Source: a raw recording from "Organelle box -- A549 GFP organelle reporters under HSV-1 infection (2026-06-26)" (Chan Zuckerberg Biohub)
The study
Live A549 human lung adenocarcinoma cells, each well carrying one GFP-tagged organelle marker (NPM1, H2BC21, SLC3A2, ACTB, G3BP1 or CLTA), are left uninfected or given mCherry-tagged herpes simplex virus 1 (HSV-1) at MOI 3 and imaged every 3 h.

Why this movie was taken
It is one field of many in a collection that films organelle reporters with and without virus; nobody chose it for what it shows. This is well B6, virus added, marker CLTA. Top left: CLTA-GFP (clathrin-coated vesicles), the archive's maximum projection, which may not span the cells' whole depth. Top right: label-free phase reconstructed from brightfield, one plane. Bottom left: the virus's mCherry, which fills infected cells, one plane. Bottom right: Hoechst (DNA), one plane. Spinning-disk confocal, 0.352 µm per pixel. Seven frames, at 0, 3, 6, 9, 12, 15 and 18 h after virus was added; cells can move, divide or detach unseen between frames. Fluorescence is reduced in size and shown with fixed contrast and gamma 0.7; the brightest parts can saturate. Bleaching, drift and focus are uncorrected. Uninfected control fields (well A6) share the layout.

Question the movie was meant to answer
Do the clathrin reporter, cell shape, nuclear DNA stain and viral mCherry signal change over 18 h after virus is added, and if so, when and in which cells?

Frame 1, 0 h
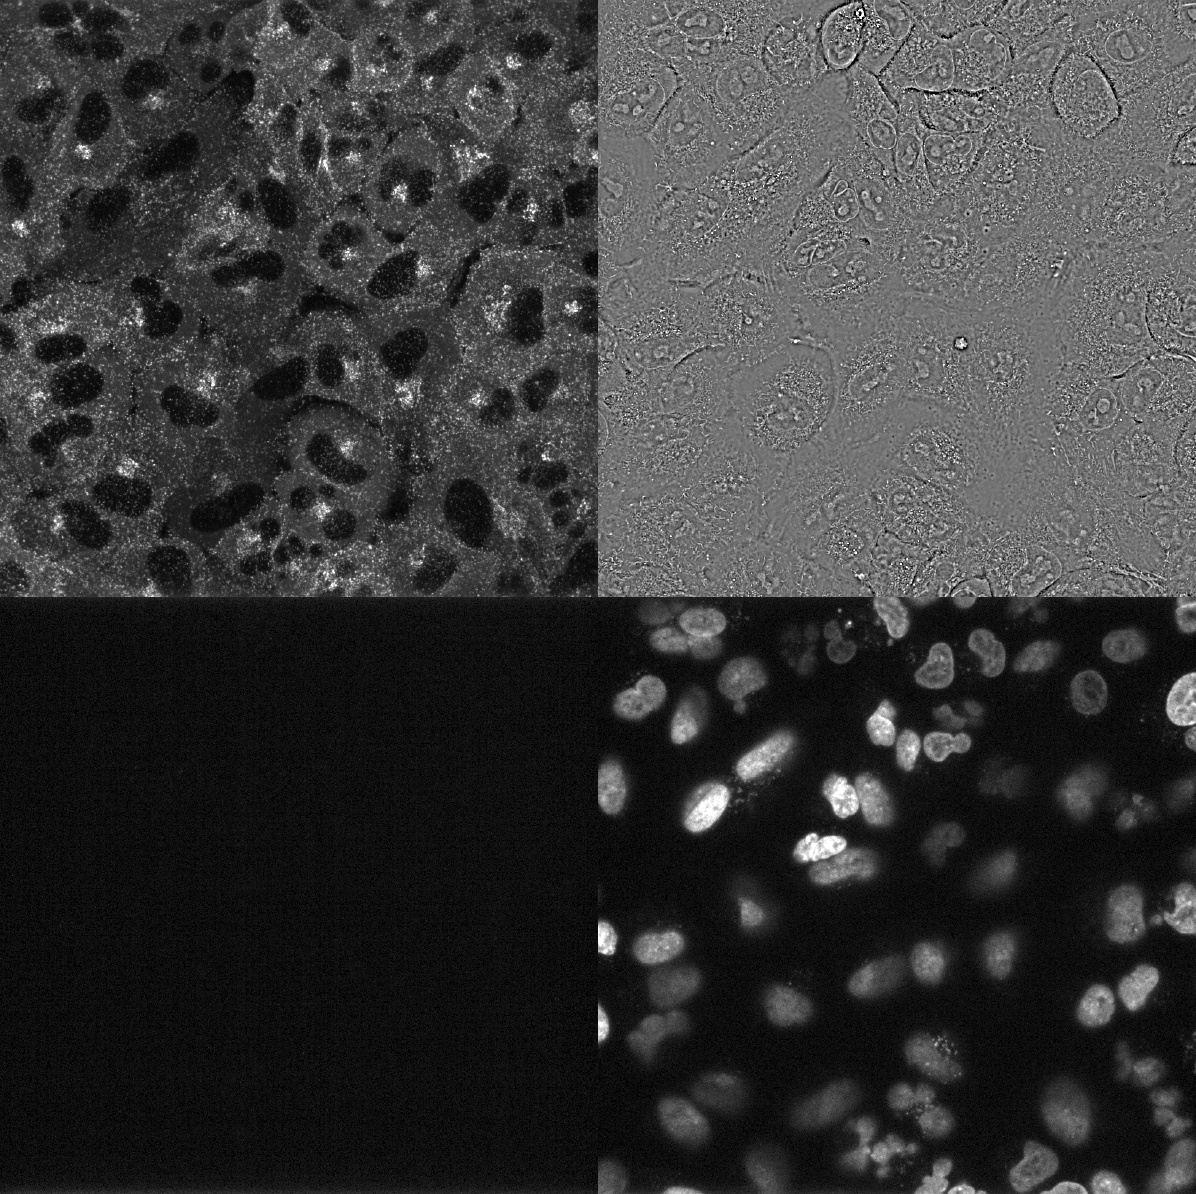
These A549 cells form a nearly confluent epithelial sheet, with clathrin working at two main sites: it coats pits that bring receptors in from the plasma membrane, and it coats carriers leaving the trans-Golgi network and endosomes. CLTA-GFP, the tagged light chain, shows both probable pools, as fine puncta scattered across each cell and a bright cluster beside many nuclei, over a diffuse, presumably unassembled cytosolic pool that is excluded from nuclei.

In other work, HSV-1 sends its capsids to nuclear pores, replicates its DNA inside the nucleus while pushing host chromatin aside, and envelops new particles on trans-Golgi or endosomal membranes. The experiment therefore asks whether infection disturbs the juxtanuclear clathrin hub, chromatin and cell shape, and in which cells.

For now no viral gene expression is detectable: mCherry is at background everywhere, as expected before the virus has had time to make protein, so its absence does not show which cells have taken up virus. Cells are mostly flat, with granular cytoplasm and visible nucleoli, and Hoechst fills most nuclei. Several cells already carry lobed or fragmented nuclei, probably from earlier faulty divisions in this cancer line, so such shapes cannot later be credited to the virus. Differences in Hoechst brightness partly reflect nuclei lying outside the single plane.

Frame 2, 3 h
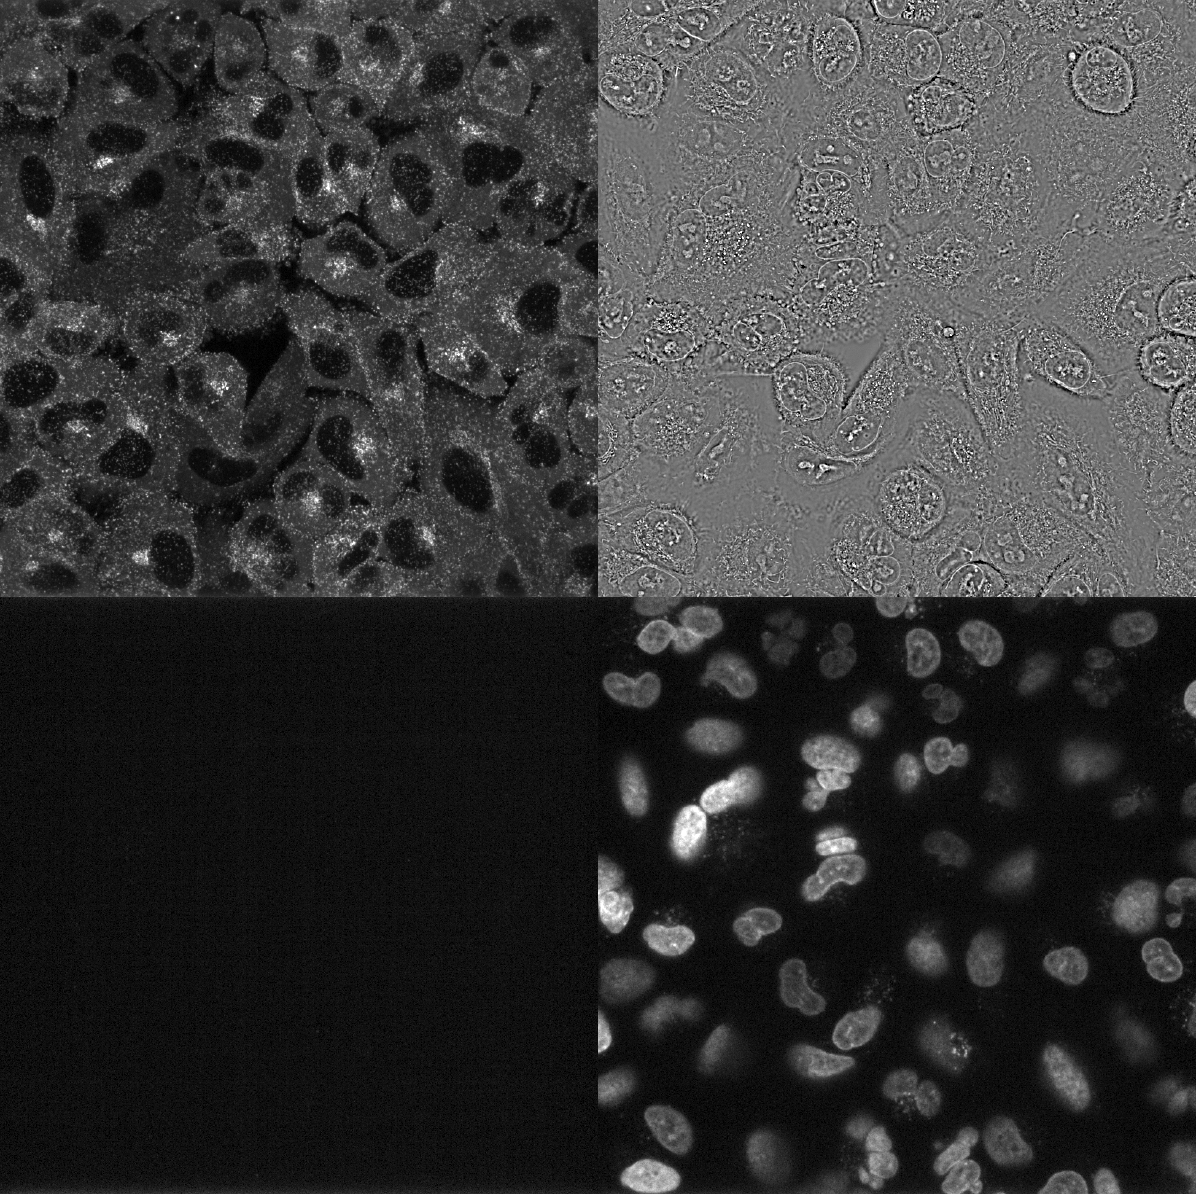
The sheet is contracting before any viral reporter can be seen. Some neighbours have pulled apart, leaving narrow gaps in the CLTA-GFP layer and one larger cell-free opening near the middle of the field, and many more cells are compact with a dark, sharp phase border: strong phase contrast now covers about a quarter of the field, against a tenth at 0 h. In other work, HSV-1 immediate-early and early proteins start remodelling the cytoskeleton within hours, so this is probably the onset of cytopathic change. Cells in uninfected wells stay flat and close their gaps over the same 3 h, which argues against ordinary migration, although those wells began sparser and a difference in handling is not excluded.

Clathrin trafficking looks intact: the juxtanuclear hubs persist in most cells, with puncta still spread through the cytoplasm. mCherry remains at background, so reporter protein has not yet accumulated and infected cells cannot be picked out.

Nuclei have shifted and many show a crisper Hoechst rim, but focus may explain this, and none is clearly emptied of chromatin. Hoechst specks beside several nuclei, some already present at 0 h, are probably dye in lysosomes or mitochondrial DNA.

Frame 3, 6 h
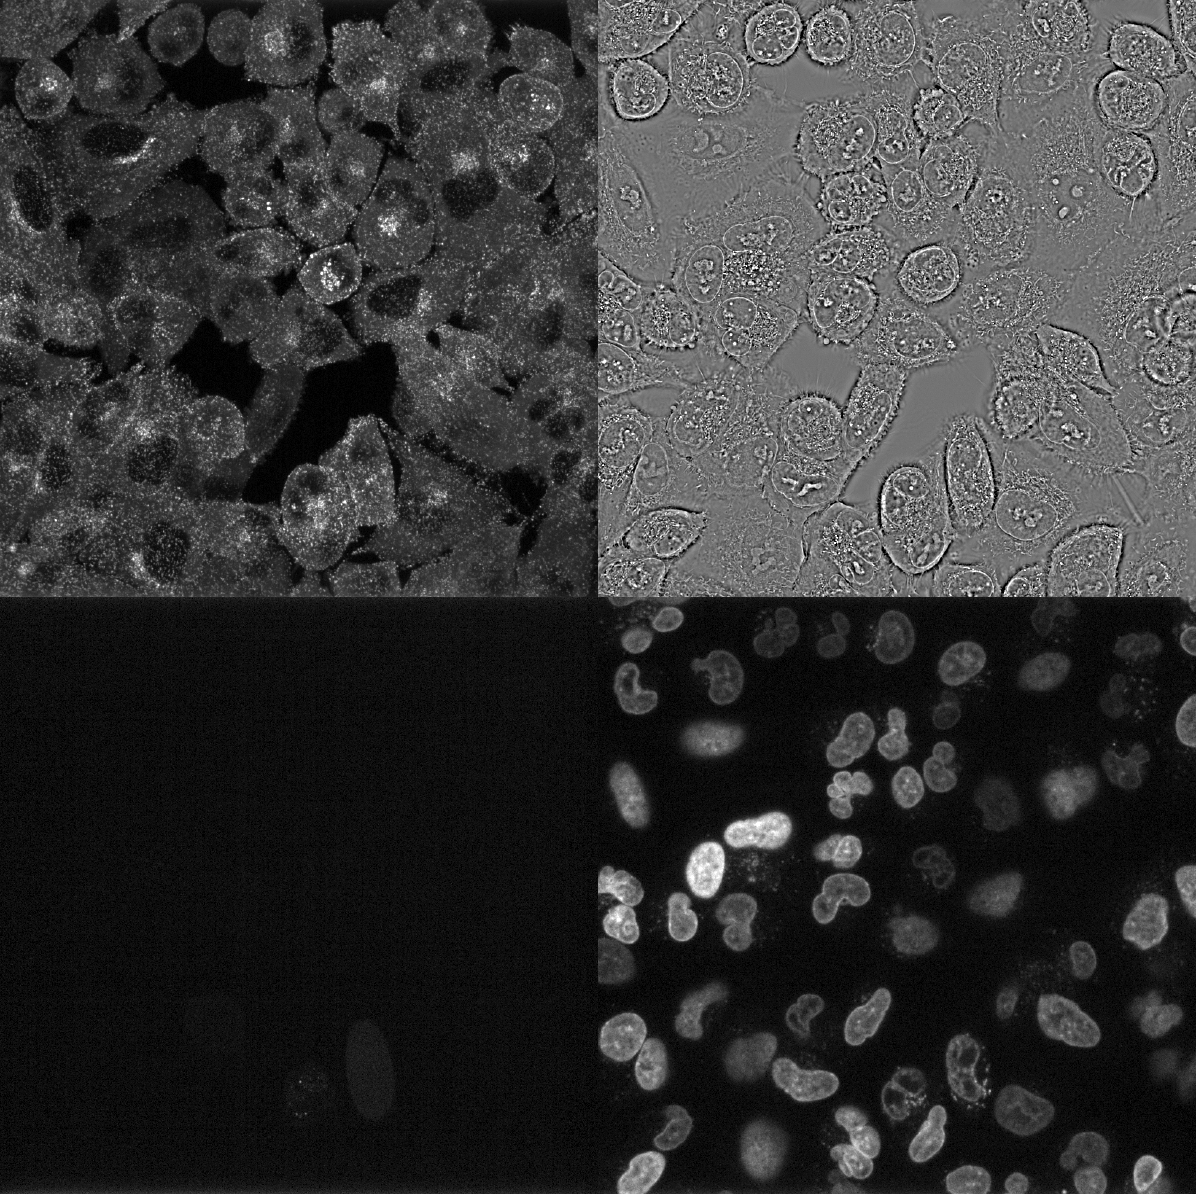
Infection has become detectable in a few cells: mCherry has accumulated faintly throughout one elongated cell beside the enlarged opening, more weakly in its compact neighbour and barely in a third, rounded cell. All three nuclei have dark interiors with Hoechst displaced to rims and strands. This fits viral replication compartments pushing host chromatin aside, though dying cells can also condense chromatin peripherally.

In the compact cell mCherry also forms bright foci inside the two hollowing nuclear lobes, apart from the Hoechst specks that lie in the cytoplasm between them. A viral product gathering in the nucleus, or aggregated tagged protein, could produce them; dye in lysosomes could not easily do so.

A rounded cell near the middle has a similar dim, rim-like nucleus but no detectable mCherry, so the reporter probably lags behind nuclear change, or focus is misleading.

Cells are rounding and detaching from neighbours far more widely than mCherry shows. Uninfected cells stay flat at this time, which strengthens the cytopathic reading. In the elongated mCherry cell the compact clathrin hub present at 3 h has scattered, possibly reflecting trans-Golgi dispersal, while its neighbour keeps a looser cluster; rounding also stacks puncta in the projection. Many mCherry-negative cells retain hubs.

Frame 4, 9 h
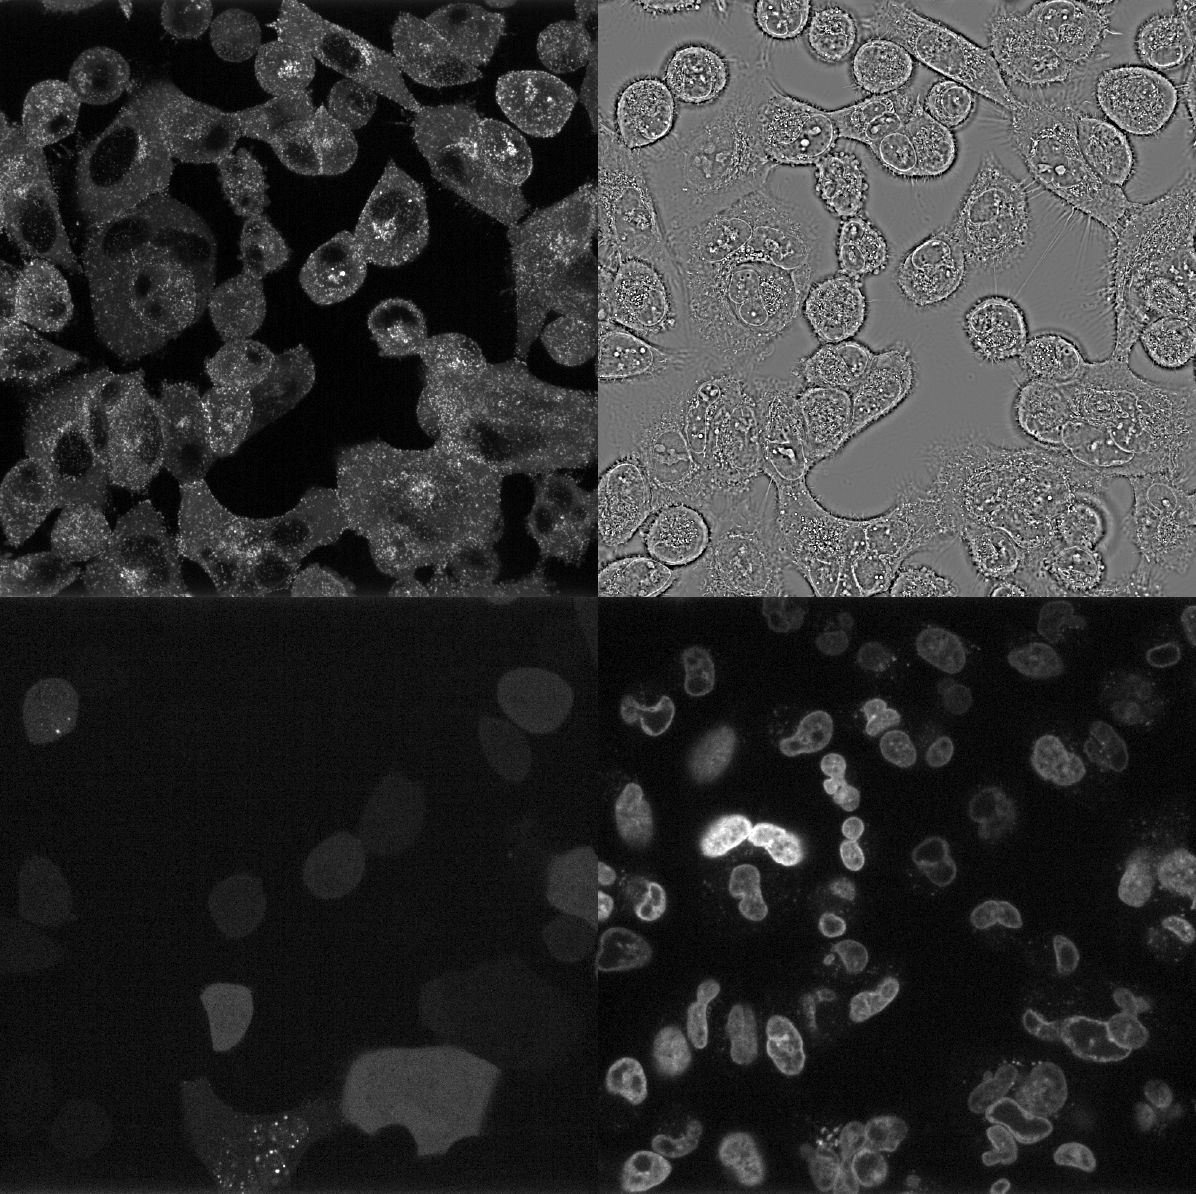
Viral gene expression is now widespread but uneven: mCherry has accumulated in a dozen or more cells, strongest in a large, flat cell at the opening's lower edge, while many stay at background. Differences in viral dose, timing or cell permissiveness could explain the spread. Several nuclei lie within that bright cell's outline, which could reflect fusion, an earlier failed division or overlap. In the multinucleate cell beside it, bright mCherry foci sit inside nuclei, away from the cytoplasmic Hoechst specks.

The rounded central cell whose nucleus was hollow at 6 h now expresses mCherry, supporting a reporter lag, and its neighbour's nucleus has emptied as mCherry appeared.

The sheet has broken into islands and rounded cells, leaving about a quarter of the field bare, with fine retraction fibres marking lost adhesion. Some rounded cells lack mCherry, so it does not mark every affected cell.

A large mCherry-negative cell with two very bright nuclei now surrounds a neighbour: the smaller cell, with its dumbbell nucleus and denser clathrin puncta, lay beside those nuclei at 6 h and now has a round outline within the larger cell. This looks like engulfment (probably entosis), though one cell lying over another is possible.

Clathrin clusters persist in both central cells and the brightest mCherry cell, so early hub loss is not general.

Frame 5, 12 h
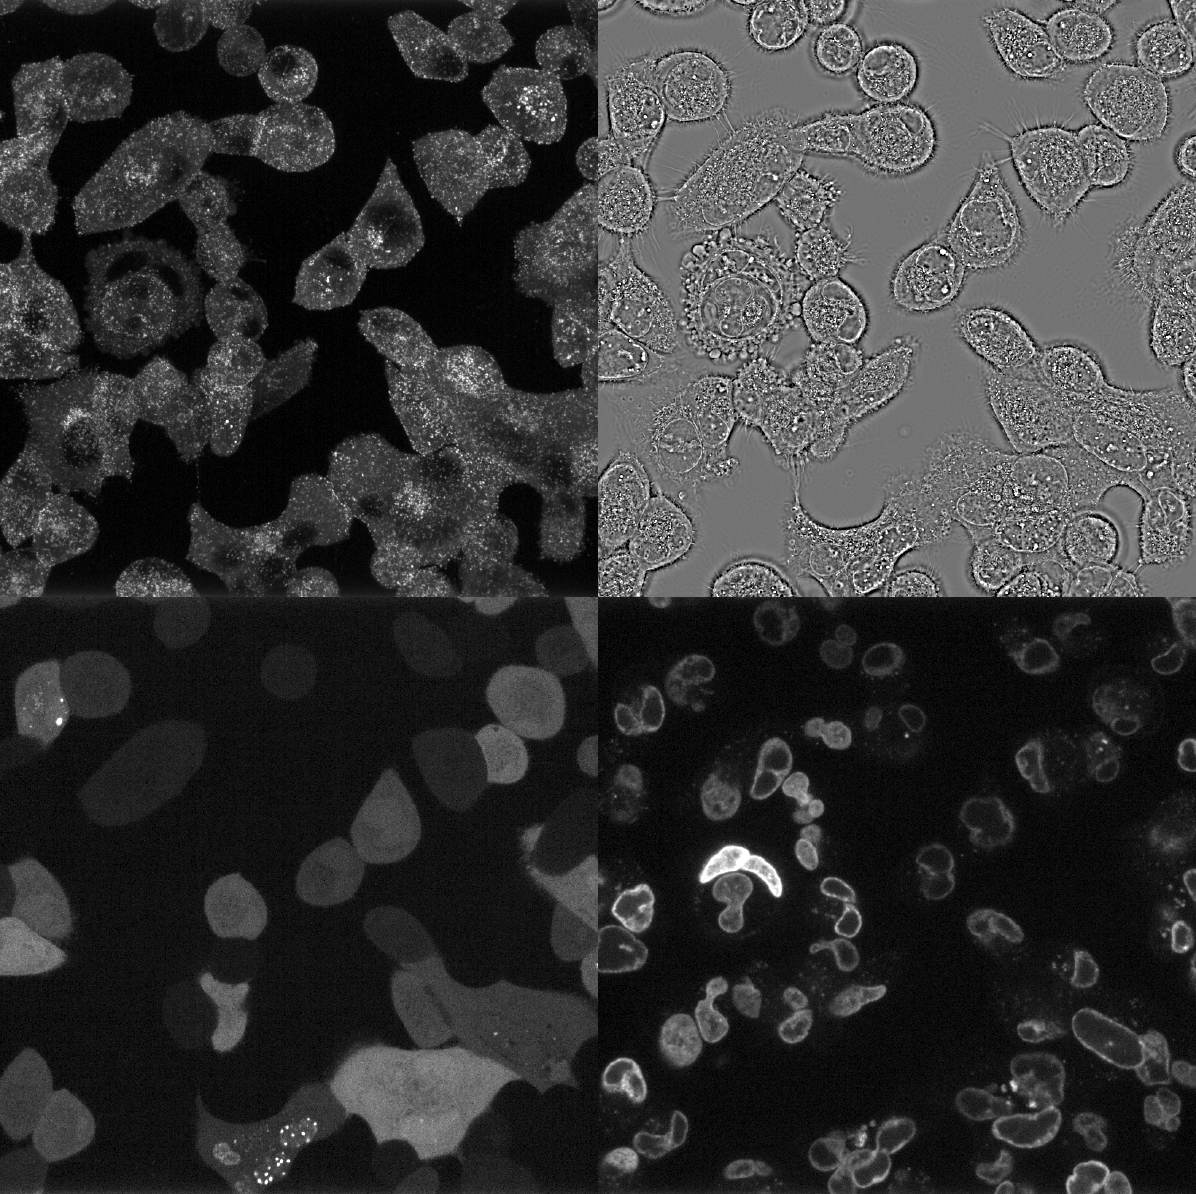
Viral gene expression has both intensified and spread: mCherry is brighter in the central pair and the large flat cell, and has accumulated in most of the cells, including the broad neighbour that was barely positive. Adjoining cells keep sharply different mCherry levels, which argues against widespread fusion, although the long upper-left cell, now faintly positive, encloses a second, partly hollow nucleus that probably came from a compact neighbour, by fusion, engulfment or overlap.

Nuclear remodelling follows the same cells. The broad neighbour's nucleus has become a smooth, swollen Hoechst rim, and a cell left of the central pair has brightened as its nuclear lobes hollowed, probably through growth of viral replication compartments. A flat mCherry-negative cell at lower left keeps filled chromatin.

The mCherry-negative outer cell of the engulfing pair is now blebbing around its whole margin, its two bright nuclei bent into crescents against the round inner cell, as a stiff enclosed body would bend them. In other work on entosis it is the inner cell that blebs as it enters (PMC12524069), so the outer cell's blebbing may reflect contraction or stress; a direct viral effect is unproven.

Clathrin puncta and several hubs persist in strongly mCherry-positive cells, so assembly survives. One upper-right cell has coarser CLTA clusters, perhaps aggregated endosomal or trans-Golgi membranes.

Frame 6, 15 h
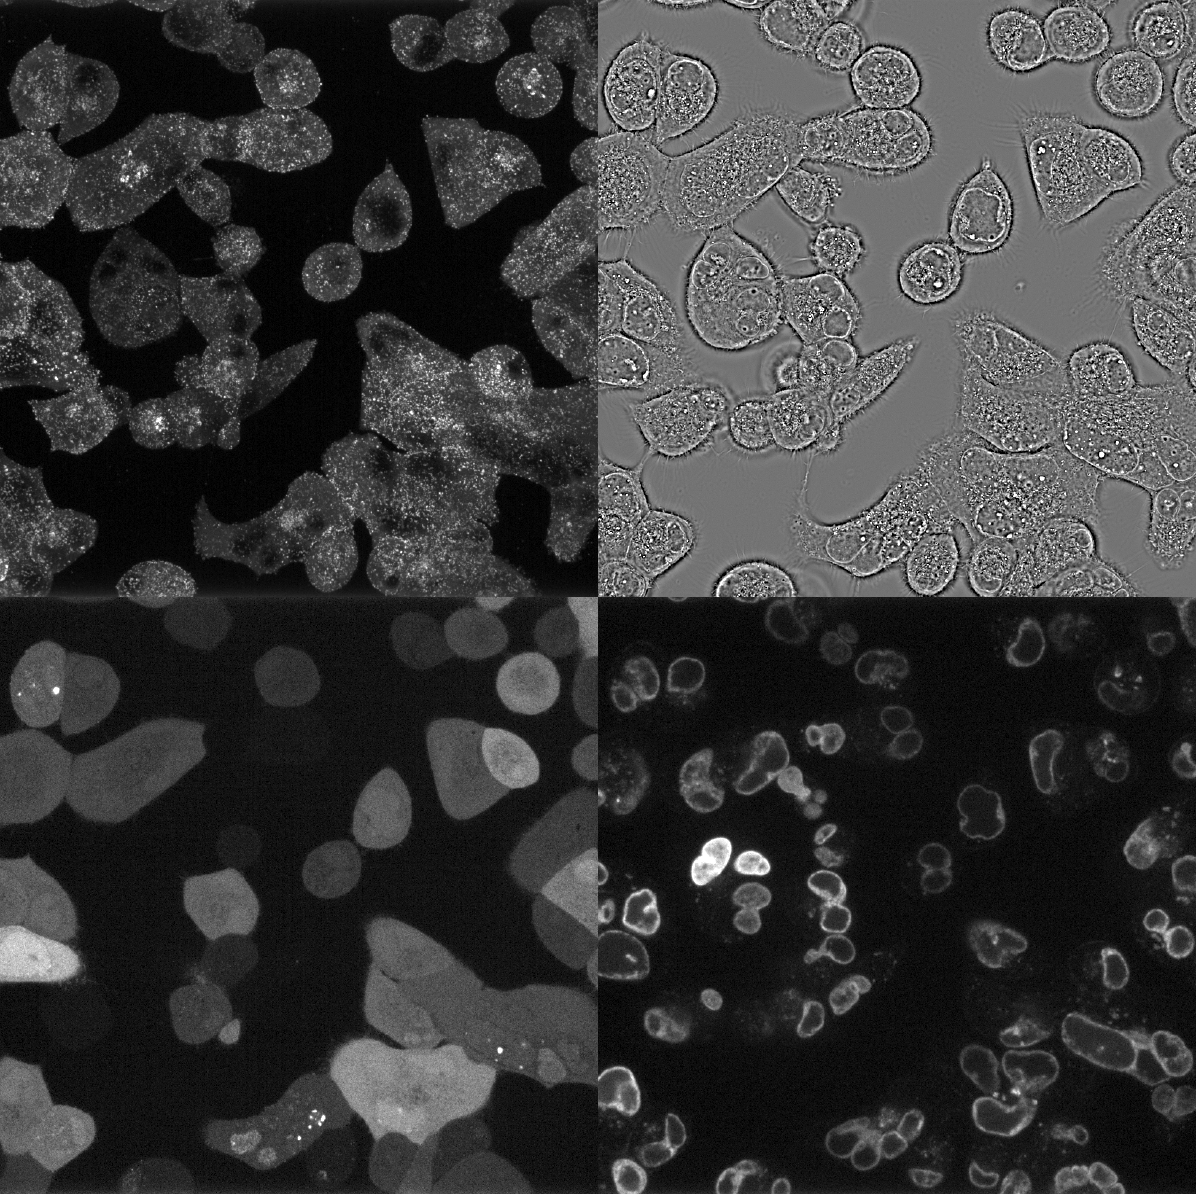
Viral gene expression keeps recruiting cells. The long cell at upper left, dim at 12 h, and its left neighbour, then still at background, now hold clear mCherry, and the long cell's two nuclei are more hollow, again tying reporter gain to probable replication-compartment growth. At lower left, the flat cell with filled chromatin has contracted and its nucleus is smaller and patchy, although mCherry is barely detectable.

Shape change is not one-way: an oval mCherry-positive cell right of centre has flattened again, so infected cells can still spread.

The blebbing mCherry-negative cell has regained a smooth margin, and its crescent nuclei have relaxed into bright ovals, which argues against completed apoptosis. The dumbbell nucleus of its probable inner cell is still beside them and intact, although the boundary between the two cells is no longer clear, so the inner cell has not visibly been digested; release, or a change in how the cells overlap, is possible.

Clathrin still assembles, but hubs change unevenly. The long cell's juxtanuclear cluster has become more compact and the upper-right cell keeps its coarse one, while the teardrop member of the central pair has lost the sharp hub it held at 12 h, perhaps through membrane dispersal as it rounds.

